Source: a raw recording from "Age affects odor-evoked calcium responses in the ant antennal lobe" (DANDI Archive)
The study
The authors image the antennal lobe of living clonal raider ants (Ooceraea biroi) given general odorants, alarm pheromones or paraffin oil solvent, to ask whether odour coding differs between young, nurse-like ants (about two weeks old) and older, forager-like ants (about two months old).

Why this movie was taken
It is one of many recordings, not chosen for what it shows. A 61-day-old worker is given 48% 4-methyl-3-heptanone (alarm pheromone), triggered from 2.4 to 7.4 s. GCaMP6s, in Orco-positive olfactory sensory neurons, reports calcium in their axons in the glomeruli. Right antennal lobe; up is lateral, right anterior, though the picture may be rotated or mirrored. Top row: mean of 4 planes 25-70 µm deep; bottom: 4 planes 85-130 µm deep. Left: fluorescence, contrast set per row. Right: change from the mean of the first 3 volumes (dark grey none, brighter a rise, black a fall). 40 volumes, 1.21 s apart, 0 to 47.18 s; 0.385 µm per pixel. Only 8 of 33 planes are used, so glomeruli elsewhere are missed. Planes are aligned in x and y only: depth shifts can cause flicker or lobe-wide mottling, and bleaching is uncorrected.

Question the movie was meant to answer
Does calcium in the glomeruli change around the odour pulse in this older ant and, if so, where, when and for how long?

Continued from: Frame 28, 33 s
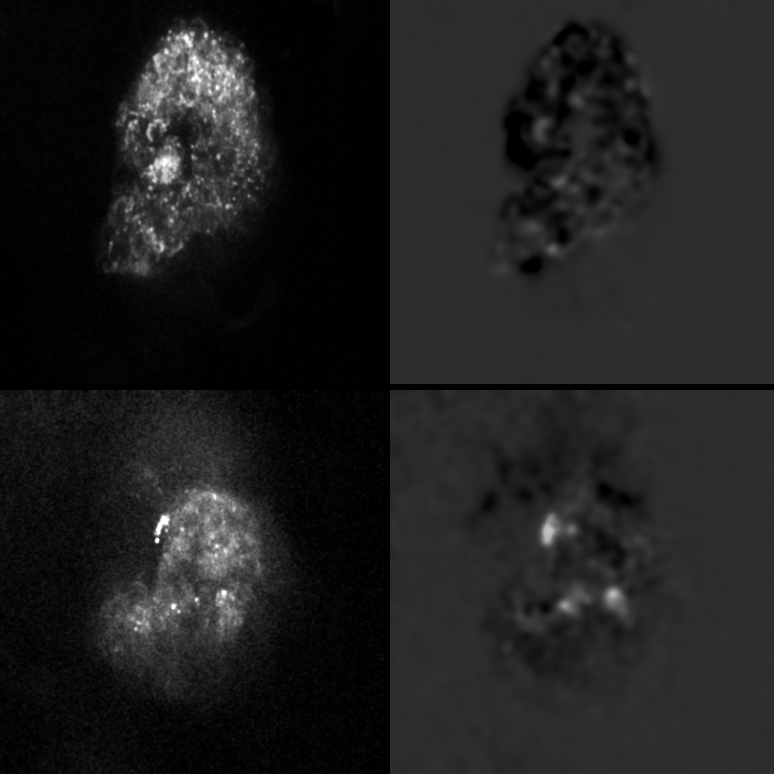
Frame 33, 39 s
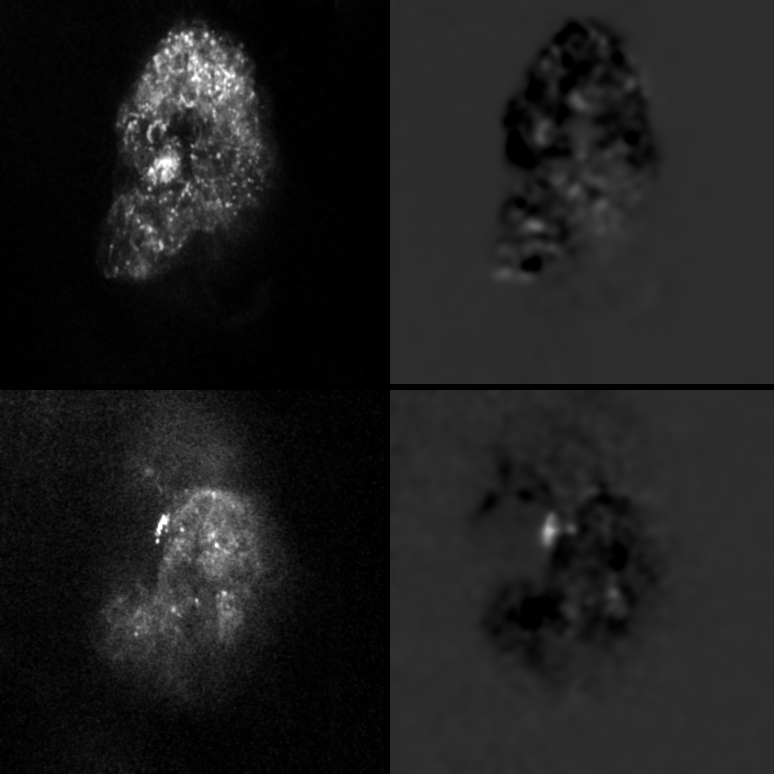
The antennal lobe appears to drift out of position again, and more than 30 s after the pulse no glomerulus holds a signal that can be assigned to the pheromone. The compact deep patch stays bright from 33 to 35 s, blurs into its neighbours at 36 and 38 s, and is only a faint remnant by 39 s. The rise over the puncta fades with it, while the hazy shallow rise returns beside the narrower end.

Terminals in the deep narrower end go from small rises to a strong fall within 6 s, too fast for bleaching alone. Inhibition of these sensory axons could lower calcium, but the shallow counterpart again favours moving tissue.

The link to position is not exact: the patch stays bright at 35 s although part of the narrower end is already falling. Uneven tissue deformation probably explains this, though spontaneous firing could contribute. The outer-flank site shows no sustained renewed rise, and falls now spread through the main deep group.

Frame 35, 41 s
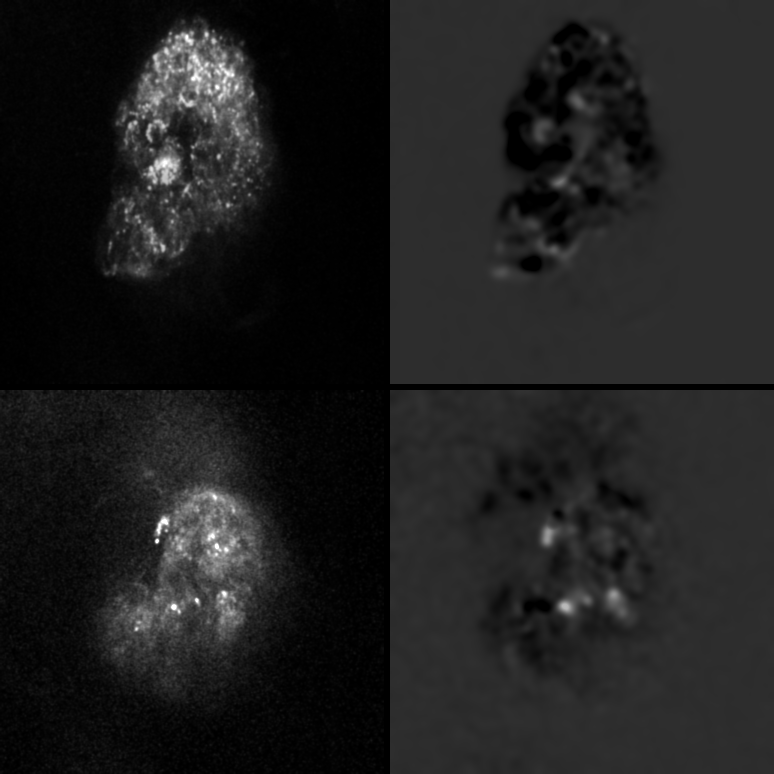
The antennal lobe springs partway back, and deep candidate inputs reappear more than 30 s after the pulse, again following tissue position. Between 39 and 40 s, the compact deep patch and the puncta brighten sharply while the broad fall at the deep narrower end shrinks to a small dark spot. The hazy shallow rise beside that end weakens and is gone by 41 s. Sensory axons could be firing spontaneously, but one shift of the lobe explains these linked changes better than a late pheromone response. The remaining dark spot lies directly beside the bright puncta, as displaced terminals would.

The return is not to the baseline position: at 41 s shallow falls deepen in the narrower end and around the bright glomerulus while the deep planes stay mostly recovered, so the tissue has probably tilted or deformed. Such uneven recovery also argues against bleaching alone. The edge spot dims as the puncta stay bright, so it remains a poor depth guide. The outer-flank site shows no renewed rise.

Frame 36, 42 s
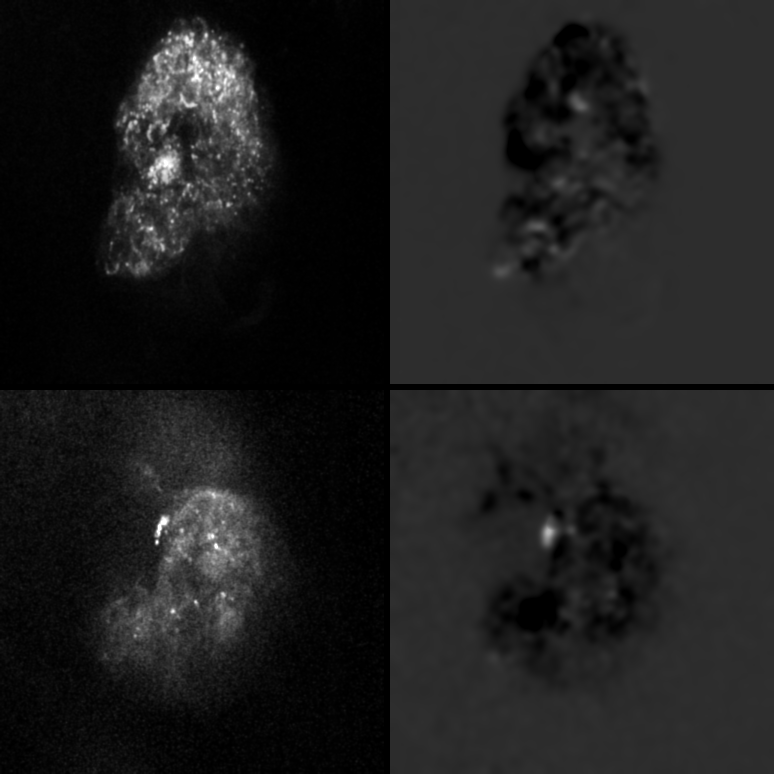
The antennal lobe shifts again, and within one volume, almost 35 s after the pulse, the deep candidate inputs disappear. The compact patch and the puncta drop to about baseline while terminals in the narrower deep end fall far below it and weaker falls spread through the main group. Sensory axons that stopped firing could lose calcium, but so abrupt a loss, shared by separate glomerular groups, fits displaced tissue better.

The shallow planes go the other way: falls ease in the narrower end and around the bright glomerulus, and the sharp terminal ring beside it breaks up. Opposite changes at the two depths support tilting or uneven deformation, and argue against bleaching or lobe-wide inhibition. The hazy shallow rise doesn't clearly return, so it is a less consistent sign of displacement than I had implied. The edge spot brightens as the puncta fade, again separating it from them. The outer-flank site shows no renewed input.

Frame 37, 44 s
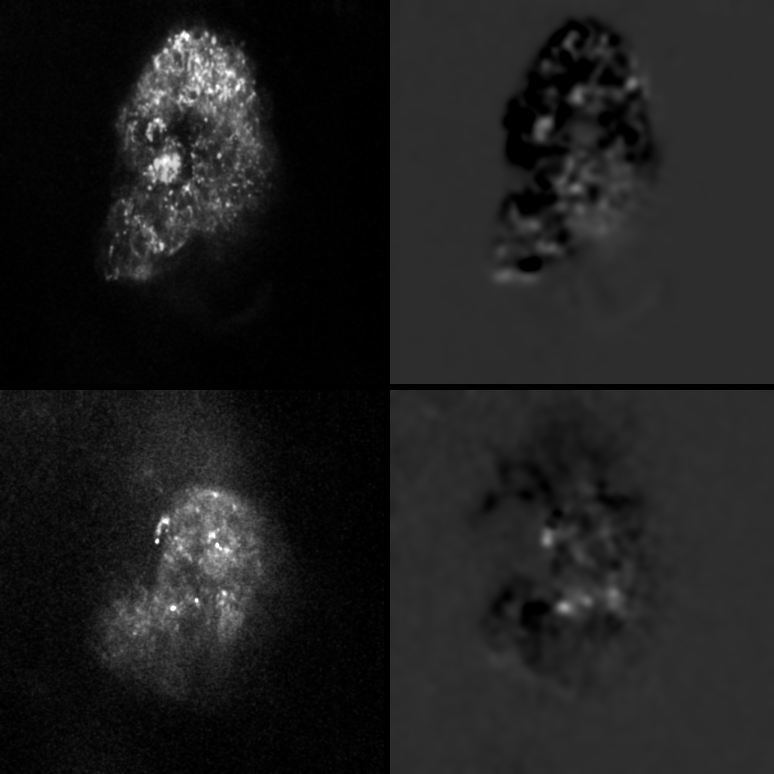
The antennal lobe shifts again, and the deep candidate inputs lost at 42 s return in one volume, more than 36 s after the pulse. The compact patch and neighbouring puncta rise together, falls ease through the main deep group, and the deficit in the deep narrower end shrinks to a dark spot right beside the puncta. Synchronous spontaneous firing could raise calcium in these sensory axons, but so quick a reversal shared by separate groups fits tissue returning to an earlier position, much as at 41 s.

The shallow planes again go the opposite way: terminals along the flank and tip fall strongly and the sharp terminal ring reappears beside the bright glomerulus, which supports tilt or uneven deformation over bleaching or lobe-wide inhibition. The hazy shallow rise returns while the deep end recovers, so my earlier pairing of that rise with deep falls does not hold for every movement. The edge spot dims as the puncta brighten, again separating the two.

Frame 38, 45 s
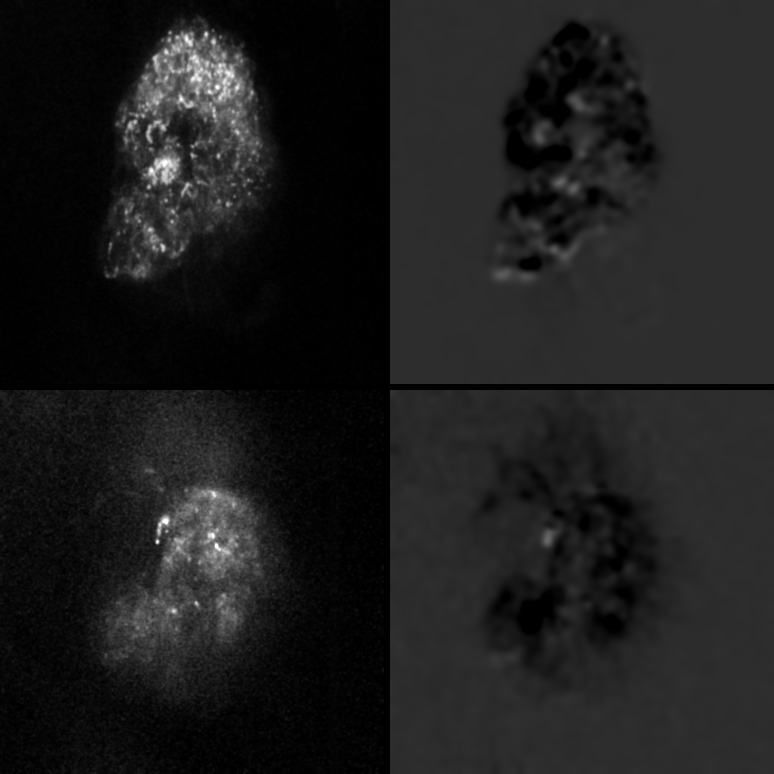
The antennal lobe shifts once more, almost 38 s after the pulse, and the deep candidate inputs vanish again in one volume. The compact patch and the puncta fall below baseline, while the deficit in the deep narrower end widens and new falls spread down the outer side of the main group and into the elongated group. Sensory axons could have stopped firing together, but the compact patch drops from about 19% above baseline to 12% below it in 1.2 s, and decay of an evoked calcium signal should not carry it below the resting level. Faint strands also reappear beside the lobe, as expected if the tissue moved in depth.

The shallow planes don't mirror the deep ones this time: falls deepen in the narrower end and persist along the flank, and the hazy rise beside that end nearly disappears. Opposite changes at the two depths, which I used at 42 and 44 s to support tilt, are therefore not a constant feature. Lobe-wide inhibition remains unlikely, because some shallow terminals near the axon-poor centre stay above baseline and the edge spot dims only slightly.

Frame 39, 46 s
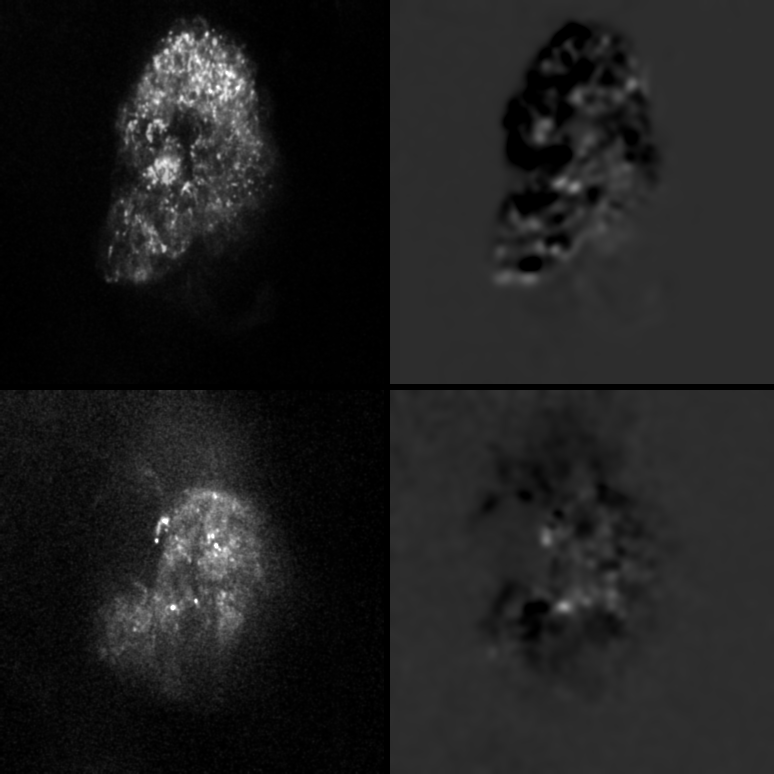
The antennal lobe springs back again almost 39 s after the pulse, and the deep candidate inputs return within one volume. The puncta brighten strongly and the compact patch more weakly, while falls ease through the main group and the deficit in the narrower end shrinks to a dark spot beside the puncta. These sites have now vanished and returned twice since 41 s. Sensory axons can fire in bursts, but bursts would not take separate groups below baseline and back together, so repeated tissue movement, probably driven by the body, remains the better explanation.

Shallow flank terminals fall further and the hazy rise beside the narrower end returns, much as at 44 s. The recovery is uneven, since the far part of the deep elongated group stays below baseline and the edge spot barely changes.

Neither the outer-flank site nor the glomerulus near the shallow tip shows renewed input, although both rose soon after the pulse began. An early response in the compact patch remains possible, but its duration cannot be measured here.

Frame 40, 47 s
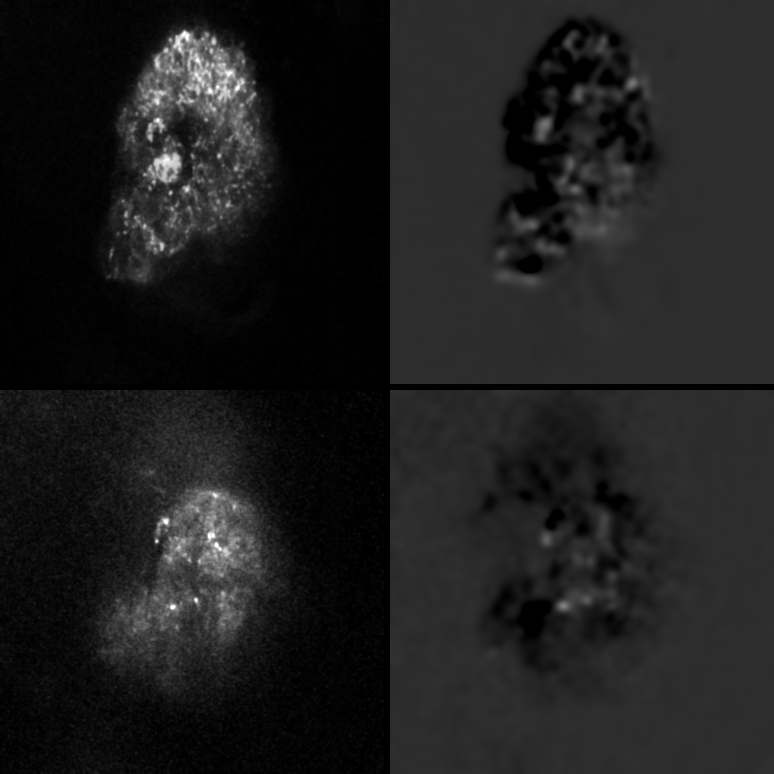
The antennal lobe shifts again as the recording ends, almost 40 s after the pulse, moving the same terminals in and out of the imaged planes. In the deep narrower end, the deficit spreads into a large dark patch while the adjoining puncta dim but stay above baseline. This loss is only partial, unlike at 42 and 45 s. The edge spot weakens further, and the fall directly beside it, already present as a dark point since 41 s, grows, as a displaced fibre would produce. In the shallow planes, the bright glomerulus becomes rounder, falls spread along the far flank and the hazy rise beside the narrower end strengthens, much as at 5 and 17 s. Local inhibition or spontaneous firing could add to these changes, but neither readily explains the whole pattern.

Overall, this trial gives a probable pheromone response rather than a proven one. The shallow glomerulus near the tip is the best candidate for real sensory input: it rose at 6 s, peaked near 11 s and faded by about 25 s, and it did not brighten again when the shallow lobe returned to similar positions. The outer-flank site, clearest at 10 s and then fading, is second. A weak response elsewhere, or one in the unseen planes, cannot be excluded.

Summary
In this older worker, odorant-sensitive neurons in the antenna send axons into the antennal lobe, where calcium in their terminals triggers transmitter release onto projection neurons and local interneurons. GCaMP6s reports that presynaptic calcium. As the pulse was triggered (2 s), deep terminals brightened broadly but did not hold. At 5 s, with the pheromone on, the whole lobe was displaced, and it had mostly sprung back by 6 s. Three sites then rose: a shallow glomerulus near the tip and a compact deep patch from 6 s, and a deep patch on the outer flank of the main glomerular group from 7 s. The tip glomerulus peaked at about 31% near 11 s and faded by about 25 s. The flank patch was clearest at 10 s, dipped and recovered by 15 s, and was almost lost by 23 s. The compact patch vanished and returned with lobe movements through 46 s. Displacements recurred at 17, 22 to 23, 27 and 39 s, then almost every volume from 41 to 47 s, on top of a lasting deep drift after about 25 s. Body muscles or the gut probably drove the movements. Broad falls mostly followed position, so they are not good evidence of inhibition, although bleaching may contribute.

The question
The movie answers this in part. Calcium probably rises in one shallow glomerulus near the tip: 19% above baseline at 6 s, about 31% at 11 s, 20% at 16 s, roughly a third of its peak or less at 22 to 23 s, and gone by about 25 s, so it lasts close to 20 s. Position explains it poorly, because the lobe was near its baseline position at 6 and 8 s, and later volumes with a matching shallow pattern lack the rise. The outer-flank deep patch is a second, weaker candidate, lasting roughly 10 to 15 s. The compact patch also rose early (6 to 10 s), but it flickered with the edge spot, and its odour-free rebounds at 28, 33, 40, 44 and 46 s make its duration unreadable. In another recording of this ant with the same pheromone, a round deep glomerulus in a similar place also rose from 6 s, but that lobe had moved too; with ethylpyrazine no comparable rise appeared there. This is still one moving trial without a solvent control, and unseen planes could hold other responses.

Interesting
1. A fibre-like spot at the deep lobe edge brightens strongly at 15 to 16 s, stays raised until about 42 s and then returns near baseline. It changes from one blob to a beaded hook as the strands beside the lobe fade, so a slow depth drift is likelier than sustained axonal calcium. I am moderately sure. Full depth stacks and a calcium-insensitive second fluorophore would separate these.

2. Lobe displacements recur long after the pulse and become most frequent at the end. In this ant's other pheromone recording the lobe also jumped at about 2 to 5 s, whereas with ethylpyrazine it stayed still until nearly 30 s; two other ants given the pheromone did not jump so clearly at onset. I am confident of the movement but not its cause; an alarm link is speculative. Filming legs and abdomen during pheromone and solvent trials would test it.

3. Shallow terminals form rings (10 and 23 s), while one glomerulus stays bright and filled. Rings probably reflect rim innervation, so a sensory response can itself look like a ring, as near the tip; the bright glomerulus may have denser terminals, higher GCaMP6s expression or greater resting calcium. I am moderately sure of the rings. Synaptic and axon staining, and imaging with spikes blocked, would test these.

